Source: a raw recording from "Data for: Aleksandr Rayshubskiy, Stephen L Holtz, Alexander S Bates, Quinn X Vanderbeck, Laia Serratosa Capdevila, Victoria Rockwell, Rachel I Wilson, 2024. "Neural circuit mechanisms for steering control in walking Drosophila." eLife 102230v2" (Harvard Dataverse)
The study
The paper concerns neural circuits for steering in walking Drosophila. This deposit holds 177 volumetric two-photon trials of the central complex from four experimental and four control flies. Names suggest pump puffs (presumably ATP) meant to activate P-EN1 neurons through the ATP-gated channel P2X2.

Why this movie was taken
It is one of the control recordings. The inferred genotype is GCaMP6f in E-PG compass neurons (60D05) and a P2X2 transgene without a P-EN1 driver. No puff is logged; puff times are unknown. The fly is inferred to be tethered on a ball; walking is not shown. Top: green is channel 1 (inferred GCaMP6f), magenta is the red detector (source unknown). Bottom: green dF/F of the same field, black-red-yellow-white for 0 to 1.8, relative to each pixel's 20th percentile, with the divisor floored in dim areas. The neuropil is not named; orientation and scale are unknown. 250 frames, 0.2421 s each, cover 0 to 60.5 s. Each averages 3 volumes of 16 planes (nominal step 6 µm), so depths overlap. Images are spatially smoothed and not motion-corrected, so brain movement can change dF/F.

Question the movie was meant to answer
In a control fly without the P-EN1 driver, where is the green calcium signal across the field, and does its position or strength change over the minute?

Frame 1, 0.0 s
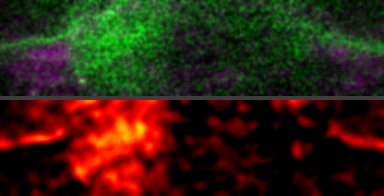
E-PG neurons form the fly's heading compass. In other work, each arborizes in a wedge of the ellipsoid body and sends output to the protocerebral bridge, and recurrent excitation with broad inhibition confines activity to one bump in the ellipsoid body. P-EN neurons receive E-PG output in the bridge and project back to the ellipsoid body with an offset, pushing the bump around as the fly turns. The experiment probably uses ATP puffs to drive P-EN1 cells through P2X2 and displace the bump. This fly lacks the P-EN1 driver, so it should show how the compass behaves without that drive, including spontaneous shifts and any leak or puff artefact.

At the start, the E-PG population is active on one side: GCaMP6f fluorescence is concentrated in one flank of the domed neuropil, with dF/F around 1 in its core, while the middle and opposite flank stay near baseline. A single broad patch fits one compass bump, probably in the ellipsoid body, though the neuropil is unnamed and overlapping depths blur individual wedges. The thin bands running outward from both flanks also read high, but their sharp edges make small brain movements a plausible cause. One frame cannot reveal whether the bump is moving or which heading it encodes.

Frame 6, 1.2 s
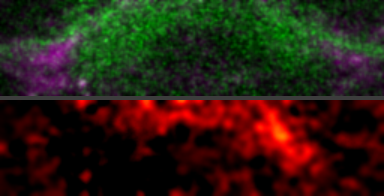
The E-PG population is handing its activity from one flank of the neuropil to the other, as expected when the compass bump moves to a new heading. The original flank weakens first: its dF/F falls from about 1 to roughly half within 0.5 s and stays low but patchy. By 1.0 s GCaMP6f signal is rising weakly on the opposite shoulder while the first flank is still active. Within the next quarter second the first flank drops to near baseline, and activity forms an arc over the crown, strongest on the far flank.

The arc suggests a fast sweep through intervening E-PG cells, but overlap of both flanks also fits a jump, with lingering calcium and volume averaging blurring the two. Without the P-EN1 driver, a turn relayed by the fly's own P-EN cells is a likely cause, though walking is not shown. The outward bands fade too, so brain movement probably contributes, but it less easily explains opposite changes on the two flanks.

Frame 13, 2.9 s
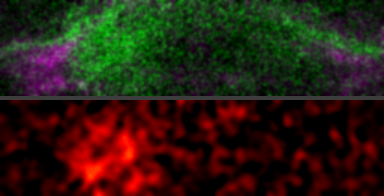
The E-PG compass activity travels back to the flank it started from, this time by a visible path through neighbouring cells. From 1.2 to 1.9 s the far flank weakens patchily while dF/F persists across the crown and the original flank stays near baseline. By 2.4 s activity is concentrated on the original side's shoulder, and by 2.7 to 2.9 s it fills that flank again, still patchy and mostly below 1, as the crown fades.

This crown, shoulder, flank order favours a continuous sweep for the return, as expected if recurrent excitation hands the bump between adjacent E-PG wedges while inhibition silences those left behind. Probably the P-EN bias reversed with a counter-turn, but walking is not shown and drift is possible. The red-channel landmarks hold nearly still while the signal crosses the dome, so brain movement is an unlikely main cause. With no P-EN1 driver, the excursion was probably spontaneous.

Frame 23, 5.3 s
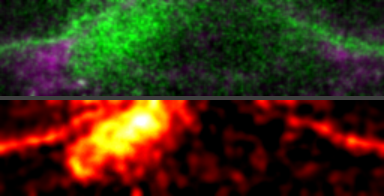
The E-PG bump fades without crossing to the other flank, then returns abruptly and much stronger. From 2.9 to 4.1 s the original flank's GCaMP6f signal sinks close to baseline, and by 4.6 s only weak activity remains in its lower part. That part recovers to about half to 0.8 by 4.9 s. Within another half second dF/F passes 1 across the flank and nears 1.8 at the shoulder, while the opposite flank stays low.

The fade could be a real drop in bump amplitude, or the bump moving partly into ring wedges outside the field; the lingering low activity followed by a peak at the shoulder fits a shift back toward the crown. In other work the E-PG bump strengthens with walking and turning, so a movement bout is a plausible trigger, though walking is not shown. Both outward bands brighten too, suggesting a brain shift, but that hardly explains such a one-sided rise. A puff or leak effect cannot be excluded.

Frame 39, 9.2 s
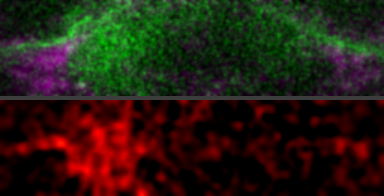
The E-PG bump makes a short excursion toward the crown, slides back along the flank, then loses most of its amplitude. By 6.1 s the shoulder cells exceed the dF/F ceiling of 1.8 as the lower flank weakens, supporting the earlier suggestion of a shift toward the crown. The peak stays there at 6.6 s, but by 7.3 s activity has returned to the flank at about 1. It rebounds at 8.0 s, with a second peak at the flank's outer edge, then falls to about half by 8.5 s and stays low and diffuse at 9.2 s.

The opposite flank never takes over, so this is a small swing of the compass, probably from P-EN bias reversing during a turn. The collapse within half a second is near GCaMP6f's decay speed, so E-PG firing probably dropped sharply. The fly may have stopped walking, or the bump may have moved to wedges outside the field. The bands fade by 9.2 s too, so a brain shift may contribute.

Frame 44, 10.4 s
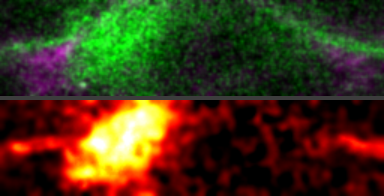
The E-PG bump regrows where it had faded, then strengthens abruptly and spreads toward the shoulder. From 9.2 to 9.7 s the flank stays weak, mostly around half with small patches higher. GCaMP6f dF/F then reaches about 1 in the core at 10.0 s, climbs further across flank and shoulder by 10.2 s, and exceeds 1.8 in places by 10.4 s, while the opposite flank stays near baseline.

Recovery from a weak remnant favours the earlier dip being a drop in amplitude over the bump having left the field. Recurrent excitation probably kept the heading stored in low-rate firing, and added drive then raised the gain, as a walking or turning bout does in other work. The upward extension probably reflects a small turn toward the crown. The bands brighten only modestly and the red-channel landmarks barely move, so brain motion is an unlikely main cause. This is the second such surge, about 5 s after the first; with puff times unknown, a puff or leak effect remains possible.

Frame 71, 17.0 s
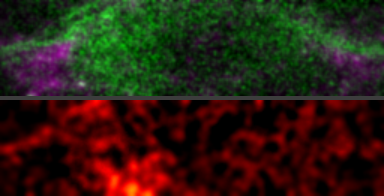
The E-PG bump stays on its original flank but sweeps along it in both directions, then twice loses most of its amplitude. Within a quarter second of the 10.4 s surge the shoulder weakens and the peak drops to the flank's base, where it stays until about 11 s. It then climbs the whole flank in about a second, and by 11.9 to 12.1 s the shoulder exceeds 1.8, the neighbouring part of the crown is strongly active and the lower flank is nearly silent. By 13.6 s the bump is back, with dF/F near 1.8 at the flank's outer base. Because it stays strong while it moves, this is good evidence for a continuous sweep, probably turns in opposite directions relayed by P-EN cells.

The two fades look different. At 14.8 s a weak remnant, about half, stays within the flank, and by 16.0 s strong activity has returned there. That favours a drop in E-PG gain with the heading retained. From 16.2 s the lower edge strengthens as the flank weakens, and at 17.0 s only the base is active, so the bump is probably sliding into wedges below the field. The opposite flank is still close to baseline.

The band beside the active flank brightens and dims with the bump while the red-channel landmarks barely move. It may therefore contain active E-PG neurites, though a shift in depth remains possible. Strong phases now peak near 6, 8, 10.4, 13.4 and 16 s, so there is no simple 5 s rhythm, and their spacing cannot separate behaviour from puffs.

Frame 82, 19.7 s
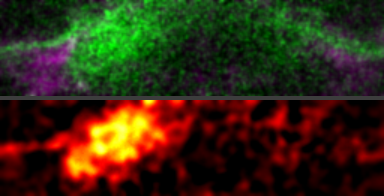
The E-PG bump leaves its usual flank for the far side, then returns over the crown and regains strength. From 17.0 to 17.5 s GCaMP6f activity at the original flank's base vanishes and the opposite flank rises to about 0.3 to 0.5, slightly more in its lower part than in its middle. At 18.0 s the signal is diffuse, with a small patch again near the base; by 18.7 s weak activity occupies the crown and far shoulder, and at 19.2 s it is nearly lost in flicker. By 19.7 s dF/F on the original flank and shoulder is well above 1.

The order base, far flank, crown, original flank fits nearly one full circuit of the compass, with the first crossing by the lower route, probably through wedges below the field. A sustained turn relayed by P-EN cells could drive this, but such low amplitude allows a jump or unstable bump instead. The abrupt strengthening, from near the noise to above 1 within about half a second, probably reflects renewed gain.

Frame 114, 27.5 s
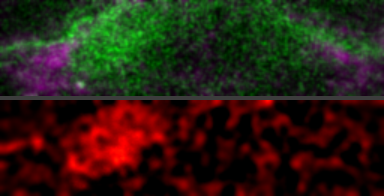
The E-PG compass keeps returning to its original flank, while the amplitude and position of its bump change partly independently. By 20.9 s activity has slid from the shoulder toward the flank's base. At 22.4 s GCaMP6f dF/F has fallen to about half without leaving that region, and by 23.3 to 23.6 s it is near or above 1 there again. Recovery in place again favours a drop in gain with the heading retained, probably by weak recurrent firing.

At 24.1 to 24.3 s the bump is at its strongest so far, beyond the 1.8 ceiling over much of the flank and outer base, and it stays strong there until about 25.5 s. By 26.2 s it has moved to the shoulder, still strong, leaving the lower flank near baseline. A turn relayed by P-EN cells probably drove this swing. By 27.5 s weak activity, about half, again covers the flank.

The neighbouring band peaks together with the flank at 24.3 s and dims at 26.2 s despite the strong shoulder, so it follows the middle and outer flank rather than total bump strength. It may carry neurites of those cells. The red-channel landmarks hold still through the peak, so sideways motion is an unlikely cause, though a depth shift remains possible.

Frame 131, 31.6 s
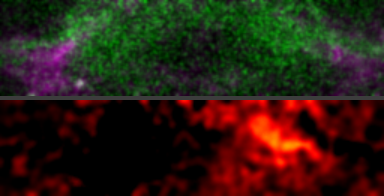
The E-PG bump surges on its usual flank, then leaves through the base and reappears on the opposite flank. Until 28.9 s the flank holds weak activity, roughly half to 0.8. By 29.6 s GCaMP6f dF/F nears or exceeds 1.8 in the flank and outer base, so drive probably rose with the heading retained. At 30.1 s the peak has slid to the lower edge of the field. Activity is weak and diffuse over both flanks at 30.9 s; by 31.3 s a faint arc runs along the lower edge into the far flank, and by 31.6 s that flank is near 1.

This repeats the base-first crossing near 17 s from a much stronger bump, so it better supports a sweep by the lower route, partly below the field, probably during a turn, though a jump remains possible. The original flank is now silent, as expected from broad inhibition around a bump elsewhere, which suggests its earlier weak remnants were real firing.

The red-channel landmarks shift together between about 28 and 29.5 s, the clearest brain movement since the first second. The bands' brightening at 28.9 s, while the bump is weak, is therefore probably motion, which does not exclude active neurites at other times.

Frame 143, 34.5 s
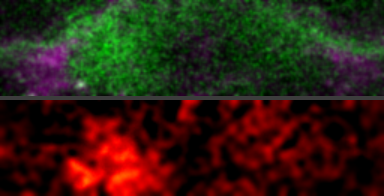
The E-PG bump holds the far flank for about 2.5 s, its longest stay there so far, then passes back to the usual flank. GCaMP6f dF/F climbs from about 1 to the 1.8 ceiling by 32.6 s, spread along the flank and shoulder. It falls to about half by 33.5 s and recovers to about 1 in the same place at 34.0 s, while the original flank stays nearly silent. Gain can therefore drop and recover on this side too, with the heading retained. Surges that appear wherever the bump sits also argue against a leak or motion artefact fixed to one flank.

At 34.0 s weak activity extends toward the crown; by 34.5 s the far flank is weak and diffuse and the original flank's lower part is at about 0.7 to 1. This fits a fast sweep over the crown, probably during a turn, but the crown is never strongly active, so a jump remains possible.

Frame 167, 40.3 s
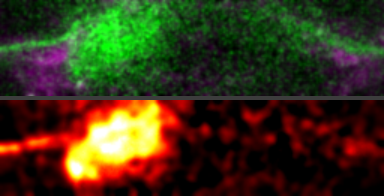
The E-PG bump appears on its usual flank for only about half a second, goes back to the far side as weak activity, then re-forms on the usual flank and surges. By 34.7 s the flank is silent again and weak GCaMP6f signal has returned to the far flank and shoulder, where it lingers until about 36 s. Such a quick exchange between separate places looks more like competition between two weak bumps than a smooth rotation. From 36.8 to 37.5 s faint activity, about 0.4, lies over the crown and the usual shoulder, and by 37.9 to 38.4 s the usual flank is back at about half to 0.8, strongest near its base.

The order far flank, crown, shoulder, flank continues the direction in which the bump left through the base near 30 s, as in the circuit near 17 to 20 s. The signal barely exceeds flicker, so an unstable bump remains as plausible as a rotation.

The flank remains near half at 39.4 s, then exceeds 1.8 across flank, shoulder and outer base within a second, while the far side stays low. Added drive probably amplified a heading already held there, and inhibition kept the rest quiet. Walking could supply that drive, though a puff effect cannot be excluded. The neighbouring band brightens with the surge while the red-channel landmarks hold still, so it may carry active E-PG neurites.

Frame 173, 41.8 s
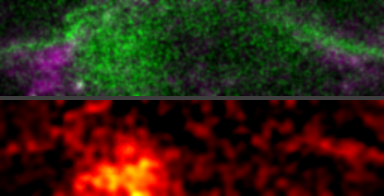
The E-PG bump loses amplitude and slides from the shoulder toward the base of its usual flank. The surge holds near or above 1.5 until 40.8 s, then GCaMP6f dF/F drops to roughly 1 within a quarter second. By 41.3 s the stronger signal lies low in the flank, and by 41.8 s it sits at about 1 along the lower edge of the field, while the shoulder is near baseline.

Lower-edge cells that were quiet at 40.3 s are now active, so a fall in gain alone cannot explain this. Recurrent excitation has probably recruited neighbouring wedges as inhibition silenced the shoulder, perhaps with P-EN bias from a turn. The shoulder's fade over about a second is compatible with GCaMP6f decay after firing dropped.

The same downward slide preceded the far-flank crossing near 31 s, but the far flank is still quiet, so no transfer is visible yet. The band beside the active flank dims and blurs while the opposite one brightens slightly, suggesting a small brain shift, but the red-channel spot near the base hardly moves.

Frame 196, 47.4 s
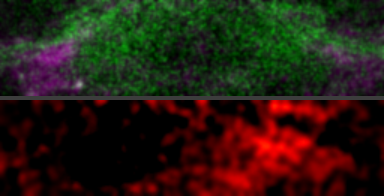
The E-PG bump twice surges up its usual flank, then sinks to the base and leaves by the lower side of the neuropil. At 42.3 to 42.5 s activity jumps from the base into the mid-flank and outer base, with GCaMP6f dF/F near 1.8, so the downward slide at 41.8 s reversed sharply. It collapses just as fast: by 43.3 s the flank is nearly silent, and weak activity runs from its base across the lower midline into the lower far flank. That transfer does not hold, and by 44.2 s only a weak remnant sits at the usual base, where it stays for about 1.5 s.

The second pass goes further. The flank and shoulder reach about 1 near 46.2 s, then activity withdraws to the base by 46.9 s. At 47.1 s it appears in the lower far flank and mid-far flank, and by 47.4 s the far flank holds about half while the usual flank is silent.

Both exits are base first, with the crown quiet, like the crossings near 17 and 31 s. This repeated order favours a sweep through the lower wedges, some below the field, probably during turns relayed by P-EN cells. The handover takes only about half a second, so a jump remains possible. The quick rises and falls in place suggest that gain changes as fast as position does.

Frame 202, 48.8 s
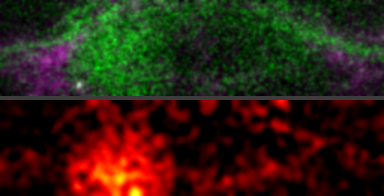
The E-PG bump strengthens on the far flank, then returns to its usual flank through the lower part of the neuropil rather than over the crown. GCaMP6f dF/F in the far flank climbs from about half to roughly 1.4 by 47.9 s. At 48.1 s activity extends lower and toward the midline, and at 48.4 s weak signal lies along the lower edge on both sides. The usual flank's base then leads at 48.6 s, and by 48.8 s that flank is well above 1 while the far side nears baseline.

This reverses the base, lower midline, far-flank order of the outward crossing just before, so the bump has swung out and back within about 2 s rather than completed a circuit. A turn and counter-turn relayed by the fly's own P-EN cells is the likely cause, though walking is not shown. Because lower-edge activity is visible on both sides during the handover, this is good evidence that the bump moves both ways along this part of the ring without the P-EN1 driver. Wedges below the field remain unseen, and calcium decay blurs the handover, so a jump is less likely but not excluded.

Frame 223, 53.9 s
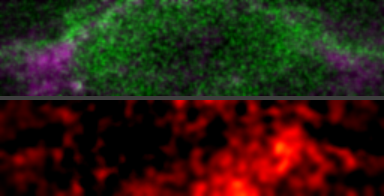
The E-PG bump swings along its usual flank, fades, flares briefly, then crosses to the far side by the lower route. From 49.3 to 50.4 s GCaMP6f dF/F near 1.5 is concentrated at the base and shifted toward the midline, while the upper flank quiets. By 51.5 s the peak is back in the mid-flank at about 0.7, and by 53.0 s only a faint remnant remains low in the flank.

At 53.2 s the whole flank brightens to about half in one step, and by 53.5 s the activity has withdrawn to the base. At 53.7 s the base is near 1 and a weaker patch is already present in the lower far flank. By 53.9 s the usual flank is silent and an arc near 0.8 to 1 runs from the lower midline up into the far flank, with the crown quiet.

The bump thus crosses in visible order, base, lower midline, lower far flank, mid-far flank, in about half a second. This makes the base-first crossings inferred near 17, 31 and 47 s more convincing, and it runs in the same direction as they do. A turn relayed by P-EN cells probably drove it; the frame interval still allows a fast jump between base and far flank. The outer edge strip at 49.6 and 50.5 s probably reflects brain motion.

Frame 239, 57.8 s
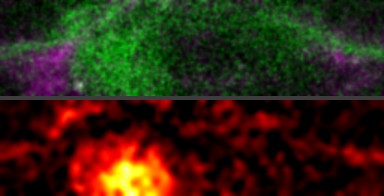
The E-PG bump builds up on the far flank, loses gain there, and returns to its usual flank, probably by the lower route. GCaMP6f dF/F climbs from an arc near 1 to about 1.5 by 55.2 to 55.9 s, with strong activity in both the middle and the lower far flank, while the usual flank stays silent, as expected from broad inhibition. By 56.6 s it has fallen to about half in place. At 57.1 s weak activity trails along the lower edge past the midline, at 57.4 s the usual flank's base leads, and by 57.8 s its lower, midline-facing part reaches about 1.5 as the far flank nears baseline.

This retraces the path of the outward crossing, so the bump seems to have swung out and back, as it did between 47 and 49 s, but with a longer stay of about 3 s. A turn and counter-turn relayed by P-EN cells is a likely cause, with renewed drive on arrival; the weak trail leaves a jump possible. The bright upper margin of the far shoulder at 54.7 to 55.2 s and the thin strip above the usual flank at 57.8 s may partly reflect brain motion.

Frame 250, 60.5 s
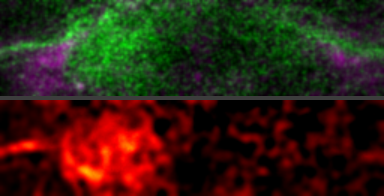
The E-PG bump fades low in its usual flank, then surges slightly higher along the ring, so its position shifts while its amplitude is weak. GCaMP6f dF/F falls from about 1.5 at 57.8 s to about 0.4 at 59.3 s, slowly enough to suggest that firing declines rather than stops at once, and the last activity lies at the lower edge, so part of the bump may be out of view. Within a quarter second it is near 1 across the mid-flank and outer edge, peaks near 1.8 at 59.8 s, and is roughly halved by 60.5 s. The far side stays low, consistent with broad inhibition.

A small turn relayed by P-EN cells probably moved the weakened bump before drive returned, so a low-amplitude remnant need not mean a fixed heading. The neighbouring band brightens with the surge while the red-channel landmarks barely move, so it may carry active E-PG neurites, but it outlasts the bump's decline and a depth shift remains possible.

Over the minute, E-PG activity leads on one flank in about two thirds of the time and on the other in about a seventh, and it varies in strength without the P-EN1 driver. Puff-evoked shifts must be judged against that mobility; unknown puff times leave a leak effect untested.

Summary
E-PG neurons behave here like a heading compass. In other work, recurrent excitation and broad inhibition confine their activity to one bump, which P-EN cells push around the ring as the fly turns; the bump also grows stronger with turning [PMC5440168]. This GCaMP6f signal fits such a bump, probably in the ellipsoid body.

The bump began on one flank, crossed over the crown to the other by 1.2 s and was back by 2.7 to 2.9 s. It then mostly swung along its usual flank, reaching its base at 11 s and the crown side at 6 and 12 s, with surges at irregular intervals and the strongest near 24 s. Weak activity visited the far flank near 17.5 s, and a strong bump left through the base near 30 s and held the far flank to about 34 s. After a half-second appearance on the usual flank, weak activity passed from the far flank over the crown and back by 38 s. The bump then made two excursions through the lower part of the neuropil and back, at 47 to 49 s and 54 to 57 s, and ended on its usual flank. Turns relayed by the fly's own P-EN cells probably drove these moves, but walking is not shown.

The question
The movie answers this partly. E-PG calcium activity lies mainly in one flank of the domed neuropil, leading there in about 68% of frames and on the far side in about 14%, and it moves repeatedly between them (31.6, 47.4, 53.9 s), usually leaving the first near baseline. Its strength also changes, from near the noise to above 1.8 dF/F, often within a second and sometimes without a clear change of place (9.2 to 10.4 s). So position and strength both vary without the P-EN1 driver. Opposite changes on the two flanks, and landmarks that shift by only about 1% of the field width, make brain motion an unlikely main cause. It matters for thin edges and bands in the first second, near 5 s and at 28 to 29.5 s. Otherwise the outward bands rise and fall with the usual flank, so they may carry active neurites; in other work E-PG cells of neighbouring wedges project alternately to the left and right bridge [PMC9477501]. They do not brighten with the far flank, so a depth shift is not excluded. Unknown puff times, unseen walking and a possibly incomplete ring leave the causes, puff effects and exact heading unresolved.

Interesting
1. E-PG amplitude often collapses and recovers in nearly the same place (9.2 to 10.4 s, 33.5 to 34.0 s). Weak recurrent firing may store the heading while walking sets gain. Confidence is moderate for recovery in place, low for the cause, since weak bumps can also shift (59.3 to 60.0 s). Record ball rotation and fit bump phase and amplitude around the whole ring.

2. Crossings through the lower route run out and back in reverse order (46.9 to 48.8 s, 53.5 to 57.8 s), so the bump moves both ways without P-EN1 drive. Full circuits are less certain: the orders at 17 to 20 s and 30 to 38 s fit one each, both base first, but rest on weak activity. Confidence is moderate for movement both ways, low for complete rotations. Image faster, include the whole ring, and silence P-EN output.

3. The bump strongly favours one flank. This could reflect a preferred heading or uneven ring input; uneven expression could contribute, since this flank's resting signal is also brighter, and the floored baseline can understate dim regions on the far side. The bias is milder in two other trials of this fly, which suggests that fixed expression is not the whole cause. Confidence is high for the bias in this minute, low for its meaning. Compare trials and flies, rotate a visual cue, and normalise to a structural marker.

